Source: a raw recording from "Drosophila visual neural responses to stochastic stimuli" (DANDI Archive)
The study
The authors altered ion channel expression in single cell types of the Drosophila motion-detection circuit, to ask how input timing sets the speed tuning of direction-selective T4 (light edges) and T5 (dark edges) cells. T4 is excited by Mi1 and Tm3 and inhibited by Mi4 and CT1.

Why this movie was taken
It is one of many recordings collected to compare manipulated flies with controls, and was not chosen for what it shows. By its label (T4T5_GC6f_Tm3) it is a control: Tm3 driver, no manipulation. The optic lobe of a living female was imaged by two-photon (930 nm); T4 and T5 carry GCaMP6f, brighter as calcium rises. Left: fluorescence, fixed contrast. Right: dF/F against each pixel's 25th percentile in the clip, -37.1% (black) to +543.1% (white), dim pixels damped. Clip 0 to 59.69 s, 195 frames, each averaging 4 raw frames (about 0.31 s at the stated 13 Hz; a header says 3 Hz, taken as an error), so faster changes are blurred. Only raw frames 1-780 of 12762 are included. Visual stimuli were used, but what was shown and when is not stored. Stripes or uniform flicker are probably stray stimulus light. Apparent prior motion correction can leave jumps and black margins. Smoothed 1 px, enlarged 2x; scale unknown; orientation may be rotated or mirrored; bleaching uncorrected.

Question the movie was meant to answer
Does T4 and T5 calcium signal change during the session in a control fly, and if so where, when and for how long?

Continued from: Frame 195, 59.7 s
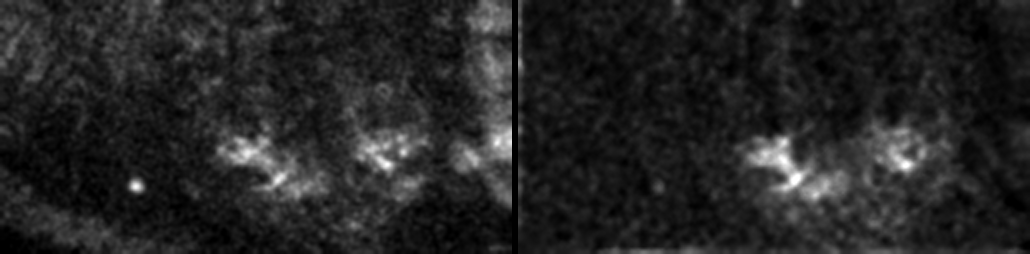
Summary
T4 and T5 cells compute motion direction by comparing fast and delayed inputs on their dendrites, then send axons to the lobula plate. Depolarization lets calcium in, which GCaMP6f reports.

Between responses the imaged population stayed near resting calcium. Five times, a band of active terminals appeared at one margin of the neuropil. The first four travelled across it in order: strongly from the band side to the fibre side (10.8–13.8 s), weakly in the same direction (23.1–24.6 s), strongly in reverse (33.2–36.0 s) and weakly in reverse (45.5–48.6 s). The fifth began at the band side (beads from 57.8 s) and was still spreading at 59.7 s. Each strong front crossed the field in about 3 s at a nearly constant pace, and single sites stayed strongly active for about 0.6 s. This is what neighbouring columns of a retinotopic map would do as an edge crosses the eye. Strands and cell bodies in the adjoining cortex often brightened with the terminals.

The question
Yes, calcium changes clearly in this control fly, in local, travelling bouts of about 1.5 to 3 s in the terminals and somewhat longer in cell bodies. A few neurites and the corner band follow a slower course, for example 25–29 s. The frames at 11.4, 12.3 and 13.5 s show one front, those at 33.5, 34.2 and 35.1 s the reverse one, and 21.2 or 42.8 s the rest between. After each completed front the array returned to rest, so I saw no lasting change. The last response is cut off.

Stimulation is the likely cause, although no stimulus record exists here. The even background, probably stray display light, rises with the first, third and fifth responses and falls with the second and fourth, equally in labelled and unlabelled tissue. Five other control flies show the same background sequence, and nearly all respond at similar times. Focus shifts do not explain the fronts, because cell bodies and compact spots kept their places apart from a brief movement near 12.3–12.6 s and a slow depth drift over the minute. The movie cannot prove which cell type responded, and one minute cannot represent the whole session.

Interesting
1. Strong fronts accompany brightening and weak ones darkening. Bright edges driving T4 and dark edges driving T5 [PMC5582866] would explain this, with T5 perhaps weaker in this plane. I am fairly confident of moving edges, less of the T4/T5 split. Stimulus logs and separate T4 and T5 drivers would test it.

2. The fronts of 10.8–13.8 s and 33.2–36.0 s ran in opposite directions, and toward the fibre side they used strips lying side by side; toward the band side the strips overlap. Adjacent lobula plate layers represent opposite directions [PMC7069908], so these may be neighbouring layers. Layer-specific drivers or edges in four directions in this plane would test it.

3. Cell bodies rose by up to about 70–90% and, at 47.7–50 s, faded more slowly than terminals. Strands linking them to the active terminals are probably cell-body fibres, which cross the lobula plate [PMC6797552]. Sparse labelling would show whether each cell body belongs to the terminals active with it.

